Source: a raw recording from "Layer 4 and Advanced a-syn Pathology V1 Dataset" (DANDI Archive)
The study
Alpha-synuclein preformed fibrils, which seed Lewy-like aggregates, were injected into mouse primary visual cortex (V1), and neuronal calcium was later imaged there in living mice: layer 4 at 3-6 months, and another mouse line at a more advanced stage.

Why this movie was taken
It is one of many recordings collected to follow V1 activity after injection; nobody chose it for what it shows, and it may be uneventful. Live Scnn1a-Cre:GCaMP8s mouse 1845, 6 months after injection; the file does not say whether it got fibrils or was a control. The run is labelled DG, read as drifting gratings; stimulus times are not stored. Two-photon imaging of GCaMP8s, a calcium indicator targeted mainly to layer 4 excitatory neurons; it brightens when they fire and does not label aggregates. Left: fluorescence. Right: same field, rise above each pixel's 30th percentile in this clip, black 0% to white +120%; fine speckle is noise, embossed edges are tissue motion. Excerpt of raw frames 121-720 of 1500 (10 per second), 4 averaged per frame: 150 frames, 0-59.6 s on the clip's own clock. Frames rigidly aligned; bleaching not corrected. Scale not recorded; view may be rotated or mirrored.

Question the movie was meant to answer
Which labelled cells change in calcium signal during the run, when, and are the changes shared or separate?

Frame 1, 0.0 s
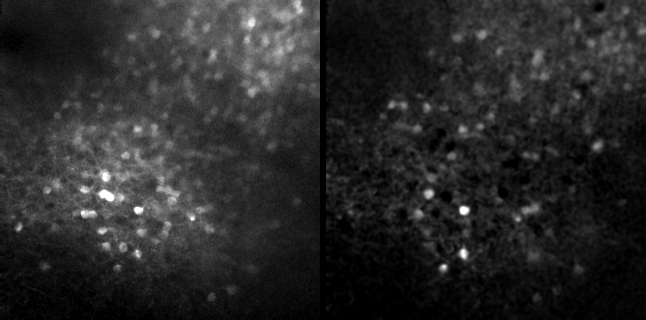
This is a patch of living mouse primary visual cortex in which mainly layer 4 excitatory neurons carry GCaMP8s. Layer 4 is the main target of visual input from the thalamus, and its cells also excite one another and are held in check by unlabelled inhibitory neurons. When a neuron fires, calcium enters through voltage-gated channels and the sensor brightens, then dims as calcium is pumped out and buffered, so each soma reports its own recent spiking. Drifting gratings normally recruit neurons according to orientation, direction and receptive-field position. The wider study asks whether seeded alpha-synuclein disturbs such activity, but this animal's treatment is unknown and aggregates are not visible here.

The network is already sparsely active. A few somata in the denser labelled group stand far above their own baselines, two of them reaching the top of the scale, while others are modestly raised. Right beside one active cell, a neighbour sits dark, at or below its baseline, so calcium is not rising uniformly even locally. The weak haze around the other labelled group probably mixes neuropil and out-of-focus cells. Resting brightness alone also reflects expression and focus. Whether a grating is on now, or these cells fire spontaneously, cannot be told.

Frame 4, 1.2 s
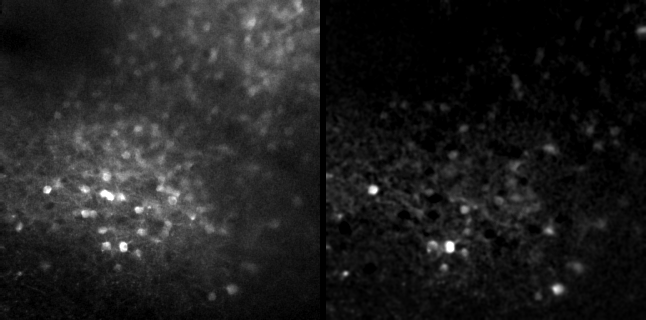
Activity has passed from one small set of layer 4 neurons to another in about a second. Of the cells active at the start, one lower soma had dimmed clearly by 0.4 s, while two others stayed bright until then and faded over the next frames, as expected when firing slows and calcium is cleared. By 0.8 s different somata were bright, including one at the edge of the dense group, an isolated cell beyond it, and the immediate neighbour of the soma that dimmed first. Both neighbours were visible from the start, so this is a switch between two cells, not one cell shifting. Drifting-grating phase or a change of stimulus could produce such turnover, but so could spontaneous firing.

The haze also begins to fall, earlier around the other labelled group than in the dense group, where it is still clear at 1.2 s. The somata hold their positions, and a simple shift of the tissue would not be expected to dim one group before the other. A drop in calcium shared by neuropil and out-of-focus cells, reaching the two groups at slightly different times, is therefore the better reading.

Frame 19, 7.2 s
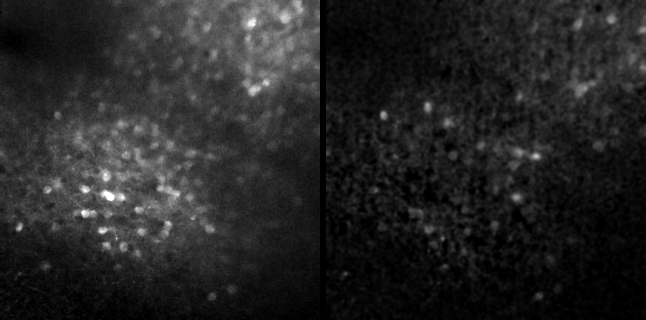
Layer 4 activity keeps changing hands, with several neurons firing in separate bouts. The saturated lower soma faded by 2.4 s, when a neighbour deeper in the dense group peaked. At 4.8-5.2 s the soma on its other side peaked in turn, while the cell that had dimmed first recovered only to about half its starting signal, so even touching neighbours fire at different times. In the other group, one soma rose by 2.8 s, dipped, and peaked again at 4.4-4.8 s before easing; a small cluster there was raised at 2.4-2.8 s and 3.6-4.8 s, weak at 5.6-6.8 s, and recovered at 7.2 s. In that same step several somata at the dense group's upper and far margins became active together, one for a second time, while the lower cells were near baseline.

Different stimulus tuning or grating phase could separate these responses, but so could spontaneous recurrent activity.

Beneath them, the haze rises and falls across the field, strongest near 2.4, 4.8 and 7.2 s, including in cell-poor tissue. Fine tissue structure does not change with it, so shared calcium in neuropil and out-of-focus cells is more likely than focus shifts. The onset at 7.2 s is partly shared between somata and haze.

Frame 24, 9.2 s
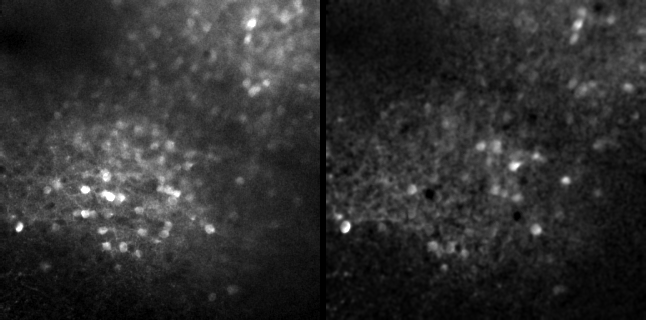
Layer 4 firing shifts again, from the dense group's upper margin to its far side and lower edge. Two upper somata, strong at 7.2-7.6 s, had weakened by 8.4 s. A lower-margin soma then rose within one step, at 8.4 s, and stayed high. From 8.8 s a far-side soma and a nearby pair brightened, joined by several lower-edge cells, an isolated soma beyond the far side and, most abruptly, another on the opposite flank. These onsets overlap but differ, so several cells are recruited together without firing as one. In the other group, one soma strengthened by 8.0 s and its neighbour followed at 8.8-9.2 s.

A new grating or phase recruiting differently tuned cells would fit, as would a spontaneous bout. Two spots inside the dense group look dark only because the tissue around them has brightened by about a quarter; these somata have not dimmed, and are probably neurons not taking part.

Haze climbs to its highest level so far at 9.2 s, mostly within labelled tissue, and its sharp lower limit is where the labelled tissue itself ends. Both points favour neuropil and out-of-focus calcium rising together with the recruited somata.

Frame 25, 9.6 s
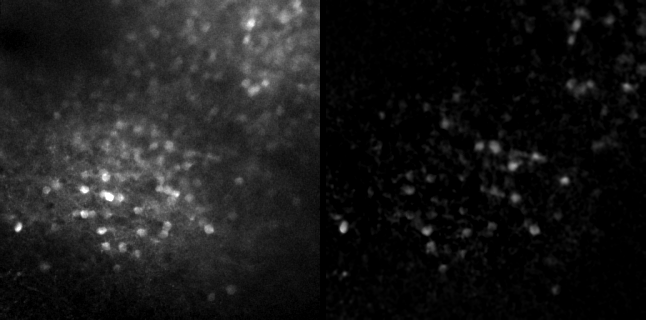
The shared haze drops back within 0.4 s, leaving a few layer 4 neurons still loaded with calcium. It falls in labelled and cell-poor tissue alike, while somata across the field move by only a very small amount, no more than in other steps when the haze did not change. The fine pattern of cells is also preserved. A fall in neuropil and out-of-focus calcium after the 9.2 s peak therefore explains the step better than a change of imaged plane. The dark spots disappear because the tissue around them no longer outlines them, not because those cells recovered.

The upper pair, the isolated soma, the far-side soma and the opposite-flank soma remain above baseline though dimmer, probably because calcium from their recent bout has not cleared. They therefore outlast the diffuse signal. A soma near the lower edge newly stands out while neighbours there fade. That could be another handover of firing, so its persistence must be checked.

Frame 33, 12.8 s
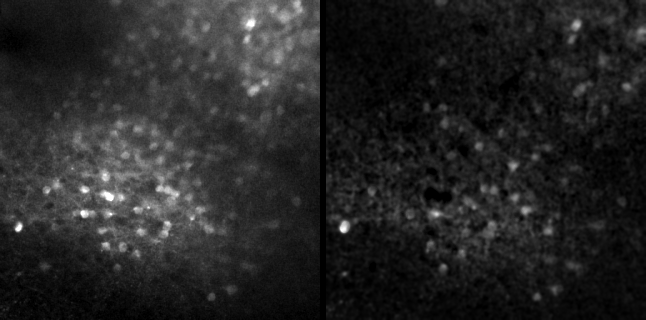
Layer 4 firing passes from a brief lower-edge bout to the other labelled group, then to the opposite flank. At 10.0 s two lower-edge somata rise together with the one at the group's lower far margin, while the haze is still low, so the event is theirs rather than a field-wide one. The two fade by 10.8 s and the third by 11.2 s, suggesting a short, partly shared burst followed by calcium clearance. The soma that stood out at 9.6 s does not persist, so that possible handover is unsupported.

At 11.2 s a small cluster in the other group strengthens again together with several upper and far-side somata. The cluster weakens by 12.4 s, while its neighbour outlasts it. At 11.2-12.0 s a thin oblique line of signal crosses the dense group's upper margin between somata, perhaps an active neurite or a row of cells partly out of focus. By 12.8 s the opposite-flank soma is strongly active again, probably a new bout. Recurrence could reflect repeated stimuli or spontaneous activity.

Diffuse haze returns from 11.2 s. One bright soma pair looks dark at 12.4-12.8 s, but it stays within several percent of its baseline while its surroundings rise, so the cells are simply not joining in.

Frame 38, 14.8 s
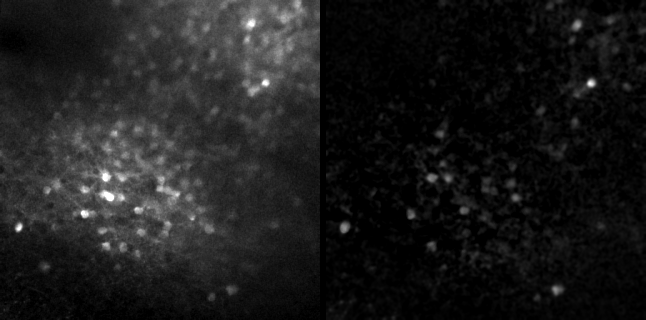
Layer 4 neurons fire in staggered bouts, ending with activity concentrated in a few separated cells. The opposite-flank soma stays saturated through 13.6 s, then fades by 14.4-14.8 s, so its bout outlasts those of many neighbours. A thin line runs from it into the dense group at 13.2-13.6 s; this is probably calcium in one of its own neurites, although it lies near the lower border of the labelled tissue.

Three far-side somata overlap and peak around 13.6 s, but fade at different rates: two are clearly falling by 14.0 s while the third lingers to 14.4 s. A lower-edge soma flashes briefly at 13.2-13.6 s. In the other group, one soma of the small cluster rises at 14.0 s and stays high, without equal recruitment of its neighbours. The isolated soma beyond the far side also brightens late.

Field-wide haze rises at 13.6 s and collapses by 14.4 s. Its strong rises have now come near 0.8, 4.8, 9.2 and 13.6 s, roughly every 4 s, which suggests a repeated drive such as successive gratings rather than chance movement. The dark pair gains no calcium as the haze falls, so its apparent recovery is only loss of contrast with its surroundings.

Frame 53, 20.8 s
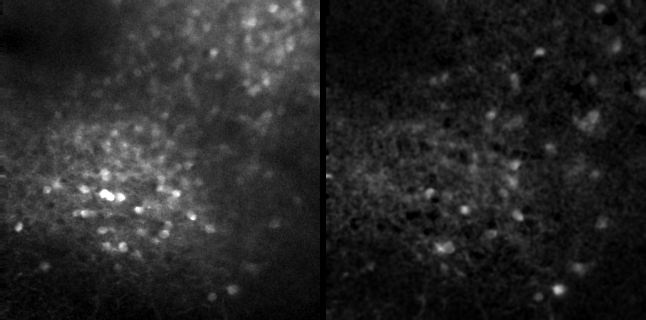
Layer 4 firing narrows to a few cells, then spreads into the tissue between the two labelled groups. A central soma in the dense group, weak at 16.0 s, fires in successive bouts: it peaks near 17.2 s, falls by 18.0 s, rises again at 18.8 s, dips, and reaches saturation at 19.6-20.4 s. The drops between peaks show that calcium clears between bouts, so this is repeated spiking rather than one slow build.

The isolated soma beyond the far side has a close neighbour that trades peaks with it: the neighbour leads at 16.0 s and, far more strongly, at 20.0 s, while the isolated soma leads at 16.8-18.8 s and again at 20.8 s. Different tuning, receptive-field position or grating phase could separate them, as could spontaneous firing.

The opposite-flank soma and the other group's brightest cells fade by 17.6 s. Several in-between somata rise together by 19.2 s, and some persist.

Haze peaks again at 16.8 and 20.8 s, keeping the roughly 4 s interval. In the last step the in-between cells were already active before the dense group's haze rose, and the central soma dimmed as it rose, so that soma follows its own timing.

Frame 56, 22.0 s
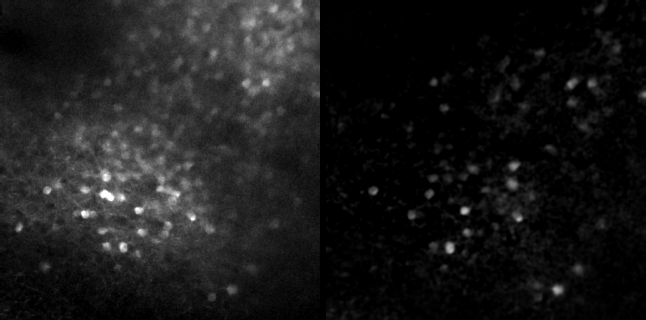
Layer 4 activity returns to several separate somata, with new bouts in both labelled groups. In the other group, two neighbouring somata rise together at 21.6 s and persist at 22.0 s, while a broader patch nearby, raised until 21.2 s, weakens. Within the dense group, a soma on the opposite flank is faint at 21.2 s, then peaks at 21.6 s, when a lower soma also appears. Both remain raised as haze collapses, so real firing is likely, perhaps through shared visual or recurrent input.

Other neurons hold their signals: a far-side pair and the isolated soma stay bright throughout, suggesting continued spiking or slow calcium clearance. A soma near the dense group's centre brightens at 21.2-21.6 s, then eases.

The stretched lower-edge signal proves to be two touching somata active together; by 22.0 s one has faded and the other remains round and bright.

The haze thins, then largely vanishes at 22.0 s in labelled and cell-poor tissue alike, following its 20.8 s peak. The outlines look sharper mainly because the diffuse signal around them has gone. That leaves the individual somata as the neurons whose calcium outlasts the shared rise.

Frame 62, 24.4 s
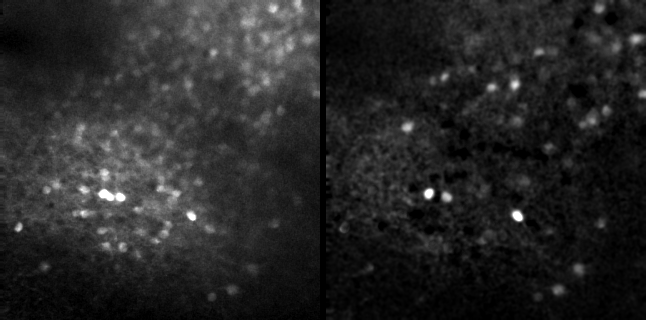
Layer 4 activity concentrates in a few strongly driven neurons. A central soma in the dense group, faint at 22.0 s, saturates by 22.4 s and stays bright through 24.4 s, including when the haze nearly vanishes at 23.2 s. Such persistence points to sustained firing rather than a shared signal. Fine lines beside it at 22.4-22.8 s may be calcium in its own neurites, but similar texture across the group leaves this uncertain.

Its close neighbour lags by well over a second, emerging at 24.0 s and strengthening at 24.4 s, so the two fire together only late. A far-side soma, already strong at 22.4 s, dips at 23.2 s and then jumps to saturation at 23.6 s, where it stays. Between the groups, one soma stays active from 22.4 s and another joins at 24.4 s, when an upper-margin soma also brightens.

Meanwhile the lower soma and the other group's pair fade. Different tuning or recurrent input could stagger these bouts. Haze returns from 23.6 s, close to the interval seen before, and outlines somata that are not joining in; the pair, back near its baseline, is probably among them.

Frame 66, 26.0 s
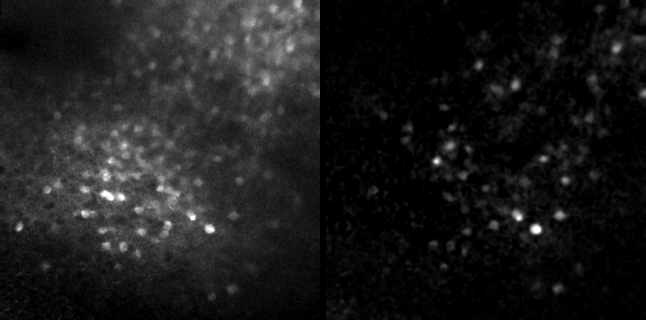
Layer 4 activity passes from the central soma and the saturated far-side soma to other neurons nearby, with the haze peaking as several of them switch on. The central soma dims at 24.8 s, is down to about a quarter by 25.2 s and reaches baseline by 26.0 s, a course that calcium clearance after firing stops can explain. Its neighbour outlasts it by about a second.

Just beyond the far-side soma, an adjacent cell, faint before, brightens at 24.8 s and saturates by 25.2 s as the first falls to roughly half. The two are bright together at 25.6 s, so their activity overlaps as well as alternates. The first cell's quick return suggests renewed firing, although its smaller outline leaves a slight focus shift or an overlapping cell possible.

At 24.8 s, the peak of the haze, several somata in the dense group's upper part and beyond its far side rise in the same step, one of the clearest shared onsets so far. The brightest upper soma persists through 26.0 s as haze vanishes, favouring real firing, perhaps through shared visual or recurrent input. The others weaken. In the other group, one soma stands out only late.

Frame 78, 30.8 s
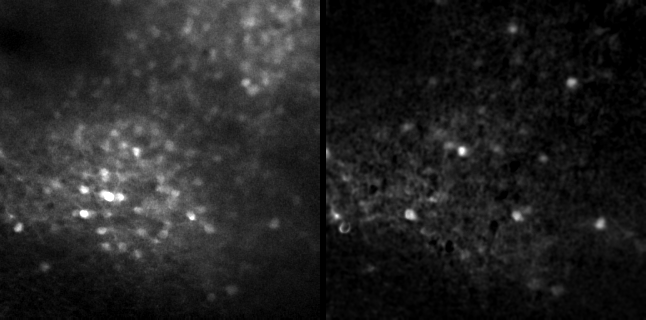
Layer 4 firing moves from the far-side pair to brief lower-edge bouts, then to strong bursts in widely separated cells. The far-side pair weakens as the field quiets at 26.8 s; the outer cell has faded by 29.2-30.0 s, while its partner brightens again at 29.6 s. The lowest soma of the dense group peaks at 27.6 s, dips, and peaks again at 29.2-29.6 s, probably two bouts, and another lower-edge soma flashes at 28.4 s.

At 29.6 s an opposite-flank soma, faint at 29.2 s, jumps and saturates by 30.0 s, and two fine lines fan from it into the group. These are probably its own dendrites carrying calcium, since they appear with the somatic rise and fade with it. A soma at the other group's lower margin jumps in the same step, so the two may share visual or recurrent input. By 30.4 s a soma beyond the far side is also strong.

At 30.8 s the scene itself changes: an upper soma and flank cells appear at once, lower-edge cells drop out, and fine tissue structure no longer matches the preceding seconds. A small shift of the imaged plane probably contributes, so these simultaneous changes cannot all be read as firing.

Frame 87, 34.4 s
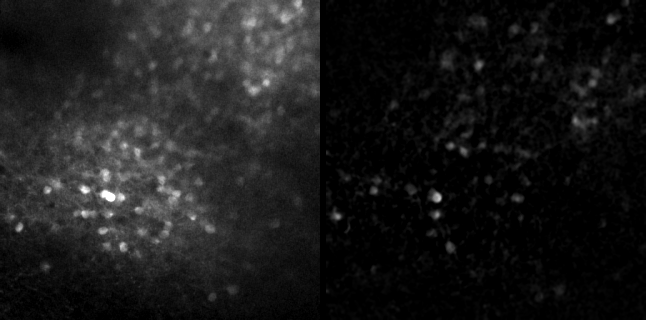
Layer 4 activity appears to move into the dense group's centre, but this coincides with a change in the tissue being imaged. A central soma, barely raised at 30.8 s, saturates by 31.2 s and stays bright through 32.4 s, while the soma just below it rises more modestly. In the same two steps an upper soma and two flank somata also come up, and lower-edge somata active just before fall to baseline. The altered fine structure persists to 34.4 s, so a lasting small shift of the imaged plane has probably brought some cells in and moved others out. The central pair's later decline and fluctuation suggest firing too, but its onset cannot be timed from this jump.

The opposite-flank soma drops sharply by 31.2 s, partly perhaps for the same reason, and the soma beyond the far side fades by 32.0 s. Later events are cleaner: by 32.8 s another flank soma and a cell at the other group's outer edge are strongly active, and both fade by 34.4 s. A lower-edge soma peaks at 33.2 s, when a small pair farther along the group also brightens.

As these decline, a cluster in the other group and somata between the groups rise from 33.6 s. Changing gratings or spontaneous recurrent activity could produce this sequence.

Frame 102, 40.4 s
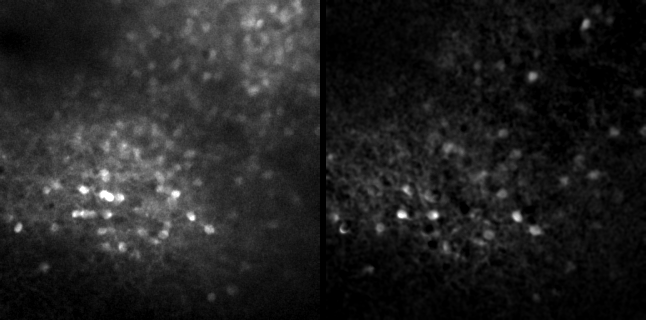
Layer 4 firing leaves the dense group's centre, passes through a quiet spell, then returns in a different set of cells. The central soma flares again at 35.2 s with its touching neighbour, as two upper somata also peak. By 36.4 s this pair is weaker, while a neighbour on one flank and the soma just below strengthen, so the central bout seems to wind down as others fire.

By 37.6-38.4 s both haze and nearly all somatic signals are low. Fine tissue structure is little changed, so this is probably a real lull in firing. The centre recovers only modestly by 39.2 s, when the inner cell of the far-side pair brightens.

Recruitment then builds in sequence. A row soma rises at 39.6 s and saturates at 40.0 s; its row partner, the soma below the centre, jumps one step later, at 40.4 s, so they overlap without starting together. The far-side pair repeats its earlier order, the inner cell first and the outer joining by 40.4 s. The other group's cluster has faded, but a separate soma there and one between the groups are active, the latter for a second time since 36.4 s. Shared visual drive or recurrent excitation could link these onsets as the haze returns; a crescent-shaped flank soma still suggests a small residual displacement.

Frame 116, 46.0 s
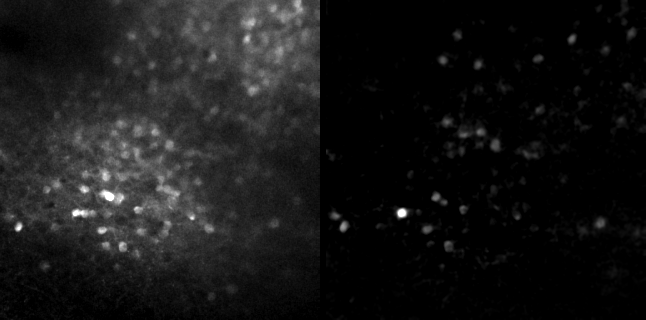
Layer 4 firing passes from the paired row to the dense group's centre, then builds to a strong burst on the outer flank. The leading row soma dips at 40.8 s, saturates again at 41.6-42.0 s, falls to about half, and returns to saturation from 44.0 s through 46.0 s. Its partner below the centre has faded by 42.4 s and has only a brief second bout at 44.8-45.2 s. So the two overlap without sharing a time course. In between, the central touching pair and a neighbour peak at 42.4-43.6 s, then ease. The inner far-side soma stays active to 44.0 s and drops to about a third by 45.2 s, long after its outer neighbour weakened.

Two outer-flank somata also saturate at 45.2 s, perhaps through shared visual or recurrent input. Fine lines between them and the row soma may be active neurites; they fade with the flank burst and the haze by 46.0 s. The row soma's persistence then favours its own sustained or repeated firing; the modest rises of many upper and in-between cells partly follow the shared haze, though some remain after it has gone.

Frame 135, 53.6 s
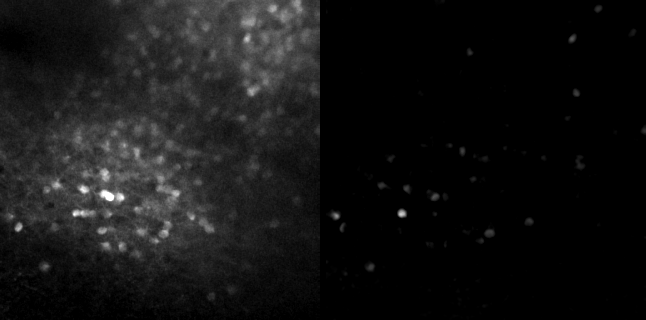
One layer 4 neuron in the dense group dominates this stretch while others fire in brief bouts around it. The row soma, strong from 46.0 to 47.6 s, dims at 48.0-48.4 s, returns to saturation at 49.6-52.4 s, and is easing by 53.6 s. Because calcium would otherwise clear, this probably reflects repeated or sustained spiking. Its dip begins while the haze is absent, so it is probably a real pause.

Its neighbours do not share this time course. A lower-edge soma peaks at 46.8-47.2 s and has largely faded by 48.4 s. At 48.8-49.2 s the row soma's partner below the centre fires alongside it, and a lower soma flares for little more than a step. A cell between the row soma and the outer flank, low at 49.6 s, saturates by 50.4 s, holds to 51.2 s and fades to baseline by 53.6 s. An upper soma and cells in the other group rise in the same 50.4 s step, perhaps through shared visual or recurrent input; by 52.4 s a soma near the centre and another near the lower edge strengthen.

One outer-flank soma shows mainly a rim from about 49.6 s, more likely a focus effect than a firing change. Most signals are weaker at 53.6 s, as haze vanishes, resembling the earlier quiet phases.

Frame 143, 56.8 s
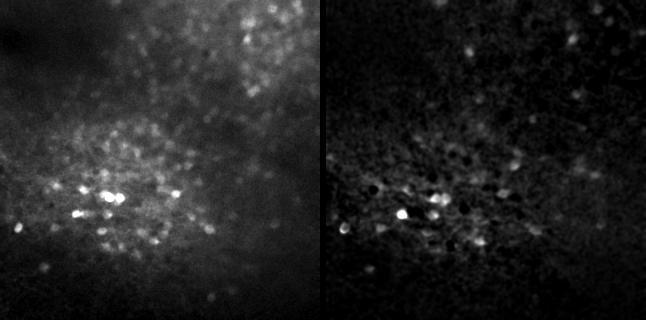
Layer 4 firing spreads from the row soma back to the dense group's centre, with staggered onsets. The row soma strengthens again by 54.4 s and is saturated from 55.2 to 56.8 s, so its easing at 53.6 s was only a dip in a long bout of sustained or repeated spiking. Its row partner below the centre stays faint until it jumps at 55.2 s, again joining after the row soma. One cell of the central touching pair then saturates at 55.6 s and stays strong; its usual partner remains quiet, and instead the soma on its other side joins at 56.4 s. Recurrent excitation or differently timed visual drive could produce this order, and it shows that adjacent cells are not tied into fixed pairs.

Other bouts are brief: a cell below the flank at 54.0-54.4 s, one well beyond the group's lower edge at 54.4-54.8 s, and an in-between soma at 55.6 s. The cell between the row soma and the outer flank returns at 55.6 s, and another lower-edge soma stays raised from 55.2 s.

The central cell saturates while haze is almost absent, and its new neighbour joins as haze returns; their separate onsets favour real firing.

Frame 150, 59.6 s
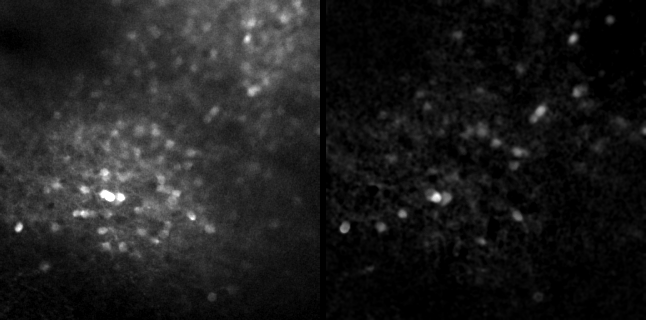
Layer 4 firing moves away from the row soma as its long bout ends, while the central cells stay active and others around the dense group fire in turn. The row soma stays strong through 58.8 s, even as haze nearly vanishes at 58.0-58.4 s, then falls over two steps, as expected when spiking slows and calcium is cleared. Its partner below the centre, strong to 57.6 s, drops by 58.0 s and stays faint when some haze returned, so its earlier stop is probably real. One central cell strengthens again by 58.8 s, outlasting its dimmer neighbour.

The outer-flank soma gives a strong, brief burst at 57.6 s, together with the haze. A marginal soma facing the other group rises at 57.6 s, dips, and peaks at 58.8-59.2 s before easing. The far-side pair is active again, but in reversed order: the outer cell peaks at 57.2 s and the inner appears only at 59.2 s, so neither cell simply leads the other. An elongated in-between signal, perhaps two touching cells, jumps at 59.6 s. One soma in the other group persists.

Overall, individual bouts are separate and staggered, yet they ride on a shared rise and fall of the field that returns about every 4 s. A repeated visual stimulus would explain that rhythm, but stimulus times are missing, and any effect of alpha-synuclein cannot be judged here.

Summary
Layer 4 excitatory neurons in V1 receive thalamic input, excite one another and are restrained by inhibitory cells that are unlabelled here. Firing admits calcium, GCaMP8s brightens, and the signal fades as calcium is cleared. Over 60 s, small and changing sets of neurons fired in bouts, on top of a field-wide rise and fall that returned every 4 s. Lower somata active at 0 s gave way to others by 0.8 s. Several somata rose together with staggered onsets at 8.8-9.2 s and more sharply at 24.8 s. A central neuron stayed active at 22.4-24.4 s, a far-side cell was saturated at 23.6-24.4 s, and separated cells burst at 29.6-30.0 s. At about 31 s the imaged plane probably shifted slightly and stayed shifted, so cells that appeared or vanished then cannot be read as firing alone. A real lull followed at 37.6-38.4 s. One row neuron saturated at 40.0 s and its partner followed at 40.4 s; the first was repeatedly strong from 44.0 to 58.8 s. Central cells and cells toward the other group were active at the end.

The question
Largely answered, except for the cause. Strong changes belong to individual somata in both labelled groups, between them and beyond the dense group's far side, and most have their own time course. They also share a rhythm. Whole-field fluorescence swings by about 4% each way at a 4 s period, and 39 of 74 measurable somata are strongest at that period compared with nearby ones, where about 7 would be expected by chance. The other grating recordings examined, from two other mice and from this mouse, have the same period; a spontaneous recording from another mouse does not. The diffuse rise peaks about 0.8 s earlier in the other labelled group than in the dense group, in both halves of the clip, and somata fall into an early and a late set. Fine tissue structure does not follow the rhythm, so neuropil and out-of-focus calcium driven by the stimulus is a better explanation than movement. Locking to gratings remains an inference without stimulus times. A continuously active neuron could look flat against its own baseline, the plane shift near 31 s limits comparison of single cells between the two halves, and alpha-synuclein effects cannot be judged.

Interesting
First, adjacent neurons peak at different times. The isolated far-side soma and its neighbour alternate at 16.0-20.8 s and prefer different points of the 4 s cycle. The far-side pair overlaps at 24.0-25.6 s with the inner cell leading, repeats that order near 40 s, and reverses it at 57.2-59.2 s. They may prefer different gratings, positions or phases, or inhibit each other through interneurons. I am confident of the offsets, but unsure of the cause. Stimulus-aligned tuning and silencing of interneurons would test this, after neuropil correction.

Second, the row soma was active for much of 40.0-58.8 s, most steadily after 44.0 s, while neighbours fired briefly. This could reflect strong drive, weak inhibition or abnormal excitability. Cortical neurons elsewhere were more active after fibrils were injected in the striatum [PMC8643497], but a link here is only speculation. Repeated trials, comparison with controls and later staining of the same cell for aggregates would help.

Third, the delay between the two groups could reflect retinotopy, if each grating reaches their receptive fields at different times, or different responses to stimulus onset and offset. In layer 2/3 of mouse V1, gratings drive neuropil more reliably than nearby somata, with fluctuations coherent over at least 200 micrometres [PMC5519560], which fits a shared diffuse signal. Running can also change layer 4 firing [PMC5030095]. Stimulus times, receptive-field maps, running records and a calcium-insensitive marker would separate these.

